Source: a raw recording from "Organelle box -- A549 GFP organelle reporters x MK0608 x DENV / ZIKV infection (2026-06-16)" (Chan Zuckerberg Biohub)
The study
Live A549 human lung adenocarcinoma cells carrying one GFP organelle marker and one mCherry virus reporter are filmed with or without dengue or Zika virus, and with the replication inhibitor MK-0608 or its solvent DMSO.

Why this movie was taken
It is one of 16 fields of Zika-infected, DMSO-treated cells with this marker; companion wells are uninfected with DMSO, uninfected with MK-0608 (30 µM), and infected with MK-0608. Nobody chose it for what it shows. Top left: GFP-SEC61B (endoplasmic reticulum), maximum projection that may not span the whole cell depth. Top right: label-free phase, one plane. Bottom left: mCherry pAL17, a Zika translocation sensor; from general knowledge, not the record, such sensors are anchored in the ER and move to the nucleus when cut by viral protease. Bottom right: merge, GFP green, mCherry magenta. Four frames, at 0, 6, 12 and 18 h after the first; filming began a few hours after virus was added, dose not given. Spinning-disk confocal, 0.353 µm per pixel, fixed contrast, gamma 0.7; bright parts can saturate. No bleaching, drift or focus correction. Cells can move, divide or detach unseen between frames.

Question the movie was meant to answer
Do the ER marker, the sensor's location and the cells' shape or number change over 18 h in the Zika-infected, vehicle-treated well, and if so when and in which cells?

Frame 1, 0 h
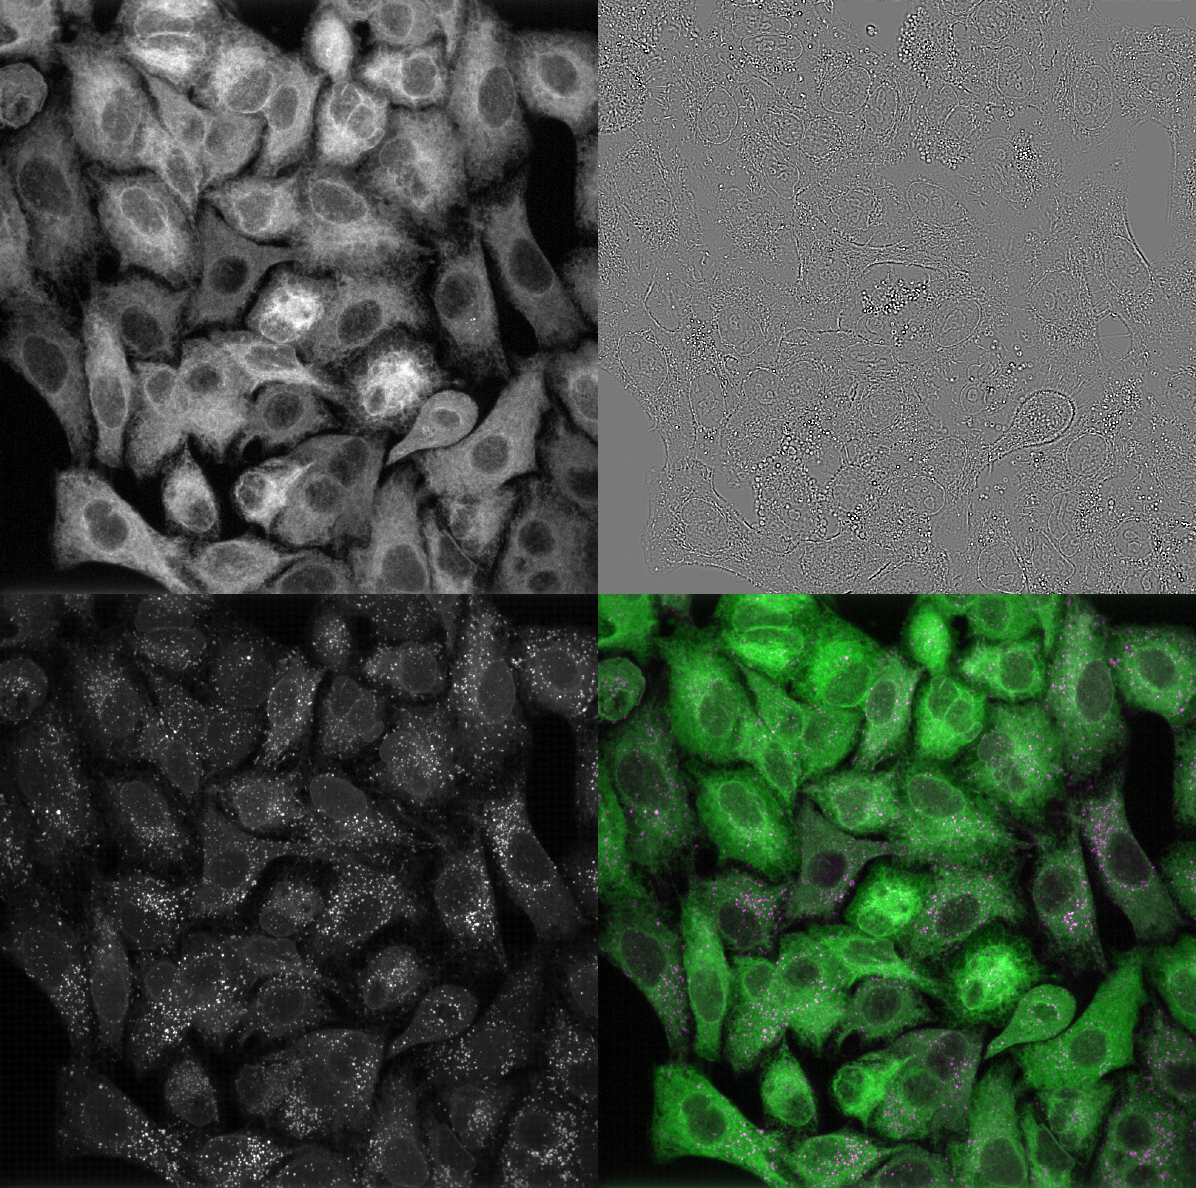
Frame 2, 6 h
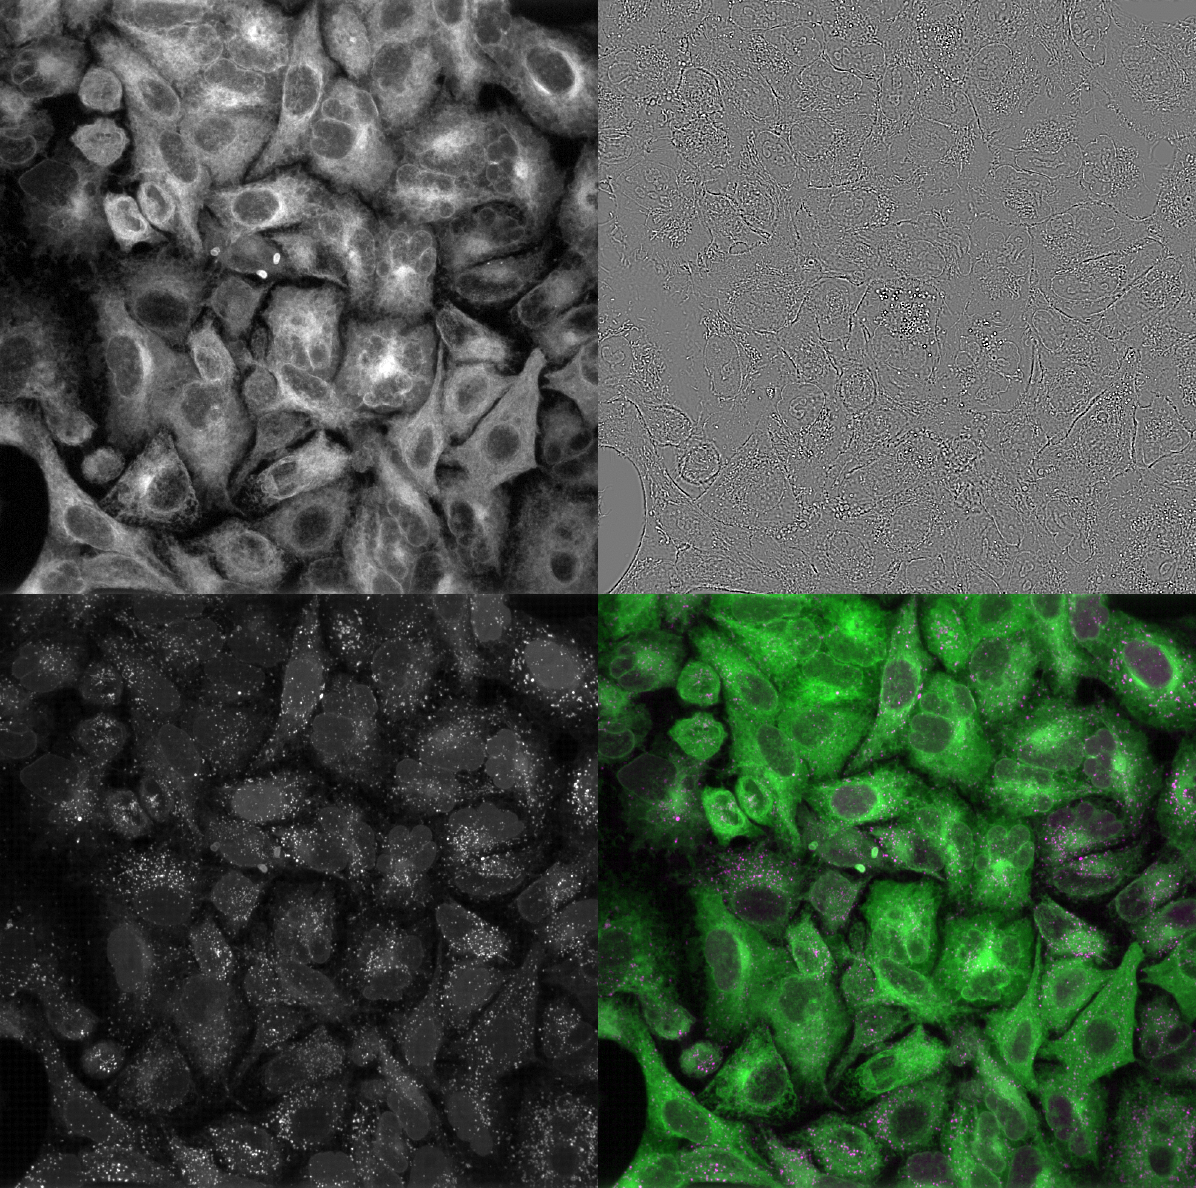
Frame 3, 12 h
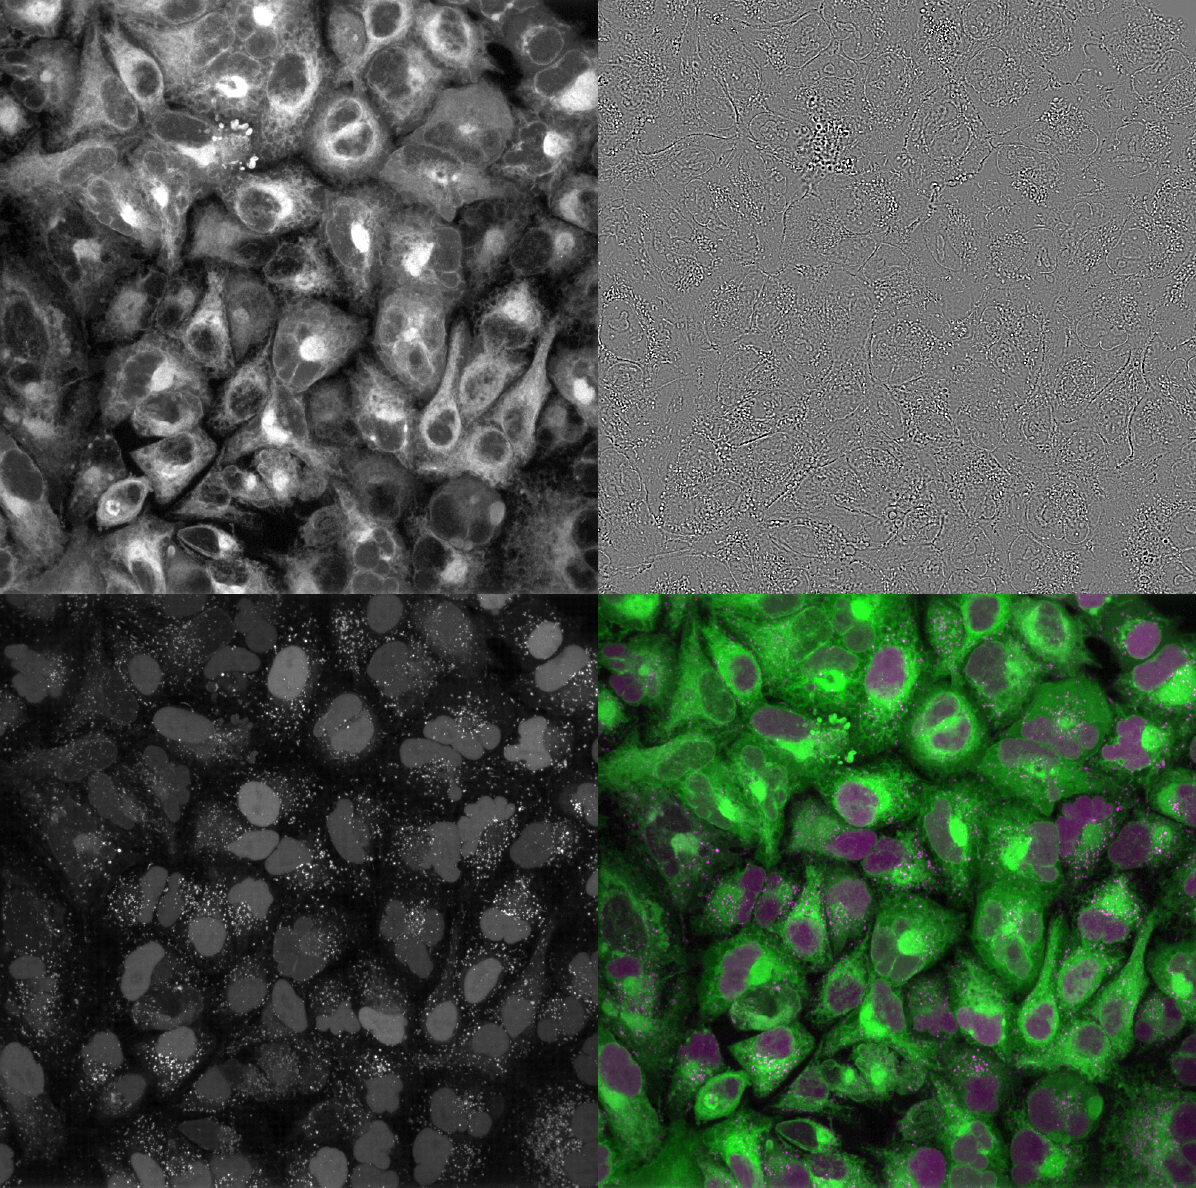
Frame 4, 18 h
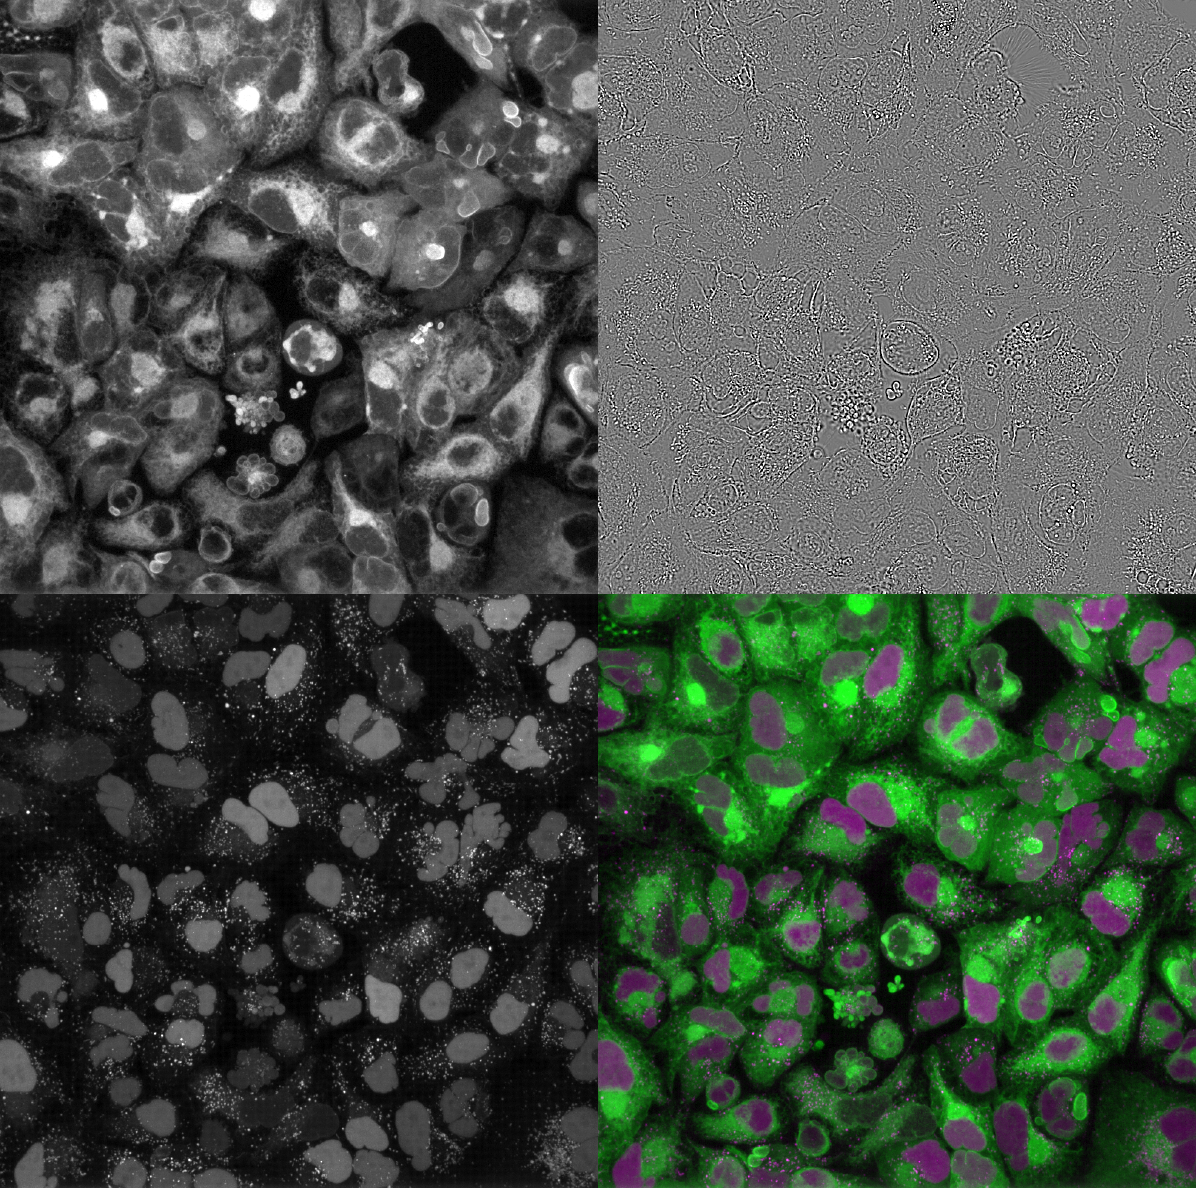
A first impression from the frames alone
A juxtanuclear ER focus condenses from a radiating patch to a smooth mass to a compact ball as the nucleus is notched around it. At 6 h SEC61B gathers in diffuse foci with radiating edges. At 12 h many cells hold smooth dense masses with nuclei curved around them, and at 18 h some masses are compact balls inside horseshoe-shaped or segmented nuclei. The smoothing and rounding suggest a change in physical state, from ER drawn to a centre to a cohesive membrane body, and not only growth. Large perinuclear ER compartments are known for Zika. The order of condensation against nuclear bending, and whether the mass pushes or both structures yield to a common cage or pull, is not settled here. Some lobed nuclei existed at 0 h and in uninfected wells, so a mass could also settle into an existing notch.

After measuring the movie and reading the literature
Zika packs the ER into a juxtanuclear mass
In Zika-infected lung cells a cell-wide membrane network gathers beside the nucleus into dense masses, a minority of them round balls by 18 hours, much as published work already describes; whether a mass bends the nucleus cannot be told from four frames.

Two links in the reported sequence were not tested: patch, mass and ball were not followed within one cell, and nuclear notching was not measured against controls. Only one mass was matched at 6, 12 and 18 h and it stayed a crescent (G); my automatic nuclear measure failed on control fields.

What is seen is the gathering of ER. In Zika-infected A549 cells SEC61B, spread out at 0 h, forms radiating patches at 6 h, dense masses at 12 h and some rounded balls at 18 h. In the main field foci become rounder (circularity 0.18 to 0.49) and edges narrow from 5.2 to 2.9 µm. Strict balls make up 31 of 197 foci at 18 h in three infected fields, against 0 of 237 foci over eight uninfected frames. With MK-0608 foci appear later and remain irregular, 0 balls of 55 foci at 18 h. Each condition is one well. Projection, gamma and contrast are shared with the controls and cannot create the foci.

The best reading is the known Zika replication compartment. The nearest paper reports ER condensing into a compact juxtanuclear body around the centrosome in SNB19 cells, mature in 23% of infected cells at 12 h and 79% at 24 h, with a bean-shaped nucleus. Live imaging shows clusters growing, merging and converging; in A549, modified ER compacts in a vimentin cage. No viral product is labelled here, so identity is inferred.

A change in physical state is not shown: outlines round, but interior variation hardly changes. Cause and order of nuclear bending stay open. Lobed nuclei are visible at 0 h and in uninfected wells, one lobed nucleus at 6 h already has a patch at its cleft, and maximum projection can mimic a notch.

One detail is left as possibly new. In 6 of 6 masses picked by eye, projected area fell by 25-56% from 12 to 18 h, including two unsaturated ones (47-48%). In two of these cells the nucleus looked more folded while the mass was smaller, unlike simple pushing by growth. Against this, mass G grew from 78 to 101 µm², one of the six became less round, peaks dimmed, field medians fell little, bright-focus counts fell in two of three fields, and four areas were inflated by saturation at 12 h. Tilt, projection or failing cells could produce it.

Verdict: gathering and compaction confirmed at the population level and already known; mechanism untested.

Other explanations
1) Aggresome-like gathering of modified ER at the centrosome in a vimentin cage, reported for Zika in A549: compatible with the best explanation; about 50% as a contributing mechanism, untested here. 2) Mass settles in existing notches: lobed nuclei are visible at 0 h and in uninfected wells (not counted), and one lobed nucleus at 6 h has a patch at its cleft; against, an oval nucleus carried a crescent mass for 12 h (G). About 40% as a contributor. 3) Stress or crowding without virus: uninfected fields become dense with 0 of 237 balls; under 5%. 4) Imaging artefact. Maximum projection can lay a mass above the nucleus onto it and mimic a notch, or change projected area when a body tilts or rounds; it could therefore explain part of the notching and the 12 to 18 h shrinkage (about 25% for these). It, gamma and fixed contrast are shared by the controls, so they cannot make the foci themselves (under 3%). Saturation inflates the 12 h area of A, B, E, F. Four frames cannot show order within 6 h. 5) Different cells rather than a sequence: unlikely for the six 12 to 18 h matches, open for 0 to 12 h. 6) Late shrinkage as dying cells losing signal: open; mean infected GFP falls from 12 to 18 h in 3 of 3 fields (main 0.244 to 0.214).

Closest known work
Nearest: PMC8699624 (opened): Zika in SNB19 cells; ER 'rearranges and condenses' into a compact juxtanuclear viroplasm, mature in 23% of infected cells at 12 h and 79% at 24 h, toroidal (60%) or spherical (19%), nucleus typically distorted to a concave 'bean-like' shape, centrosome at the core; nocodazole already tested. Same: gathering, compaction, nuclear bending. Left as possibly new: shrinkage of the mass within matched cells, not found in the passages read. PMC10754076 (opened): live imaging; ER clusters grow, merge and converge at the nucleus, independent of microtubules and actin; differs in reporting growth, and a text search for 'nuclear' and physical-state words gave no match. PMC13288479 (opened): A549, Zika and West Nile; modified ER compacts at the MTOC in a vimentin cage. PMC13517270 (opened): NS3 alone makes a spherical compartment that recruits ER. PMC9640912 (opened): live dengue sensor plus ER marker; perinuclear ER signal rises with nuclear sensor. PMC10766649 (opened; no relevant nuclear-shape passage). Abstracts only: PMC7708840, PMC12968617, PMC4862633 (7DMA, MK-0608 by general knowledge, inhibits Zika).

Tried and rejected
Automatic nuclear solidity: rejected, since in uninfected and 0 h frames it found only 3-27 ragged objects and missed plain nuclei; no control comparison of nuclear shape is claimed. Fixed-threshold counts are kept as support; half-maximum outlines are used for shape. Interior variation did not discriminate conditions or times, so smoothing is supported at the edge only. The wording in my first draft that four areas halved was wrong: two fell by more than half, two by 47-48%. Not run: blind scoring of lobed nuclei and unbiased tracking from 0 to 12 h.

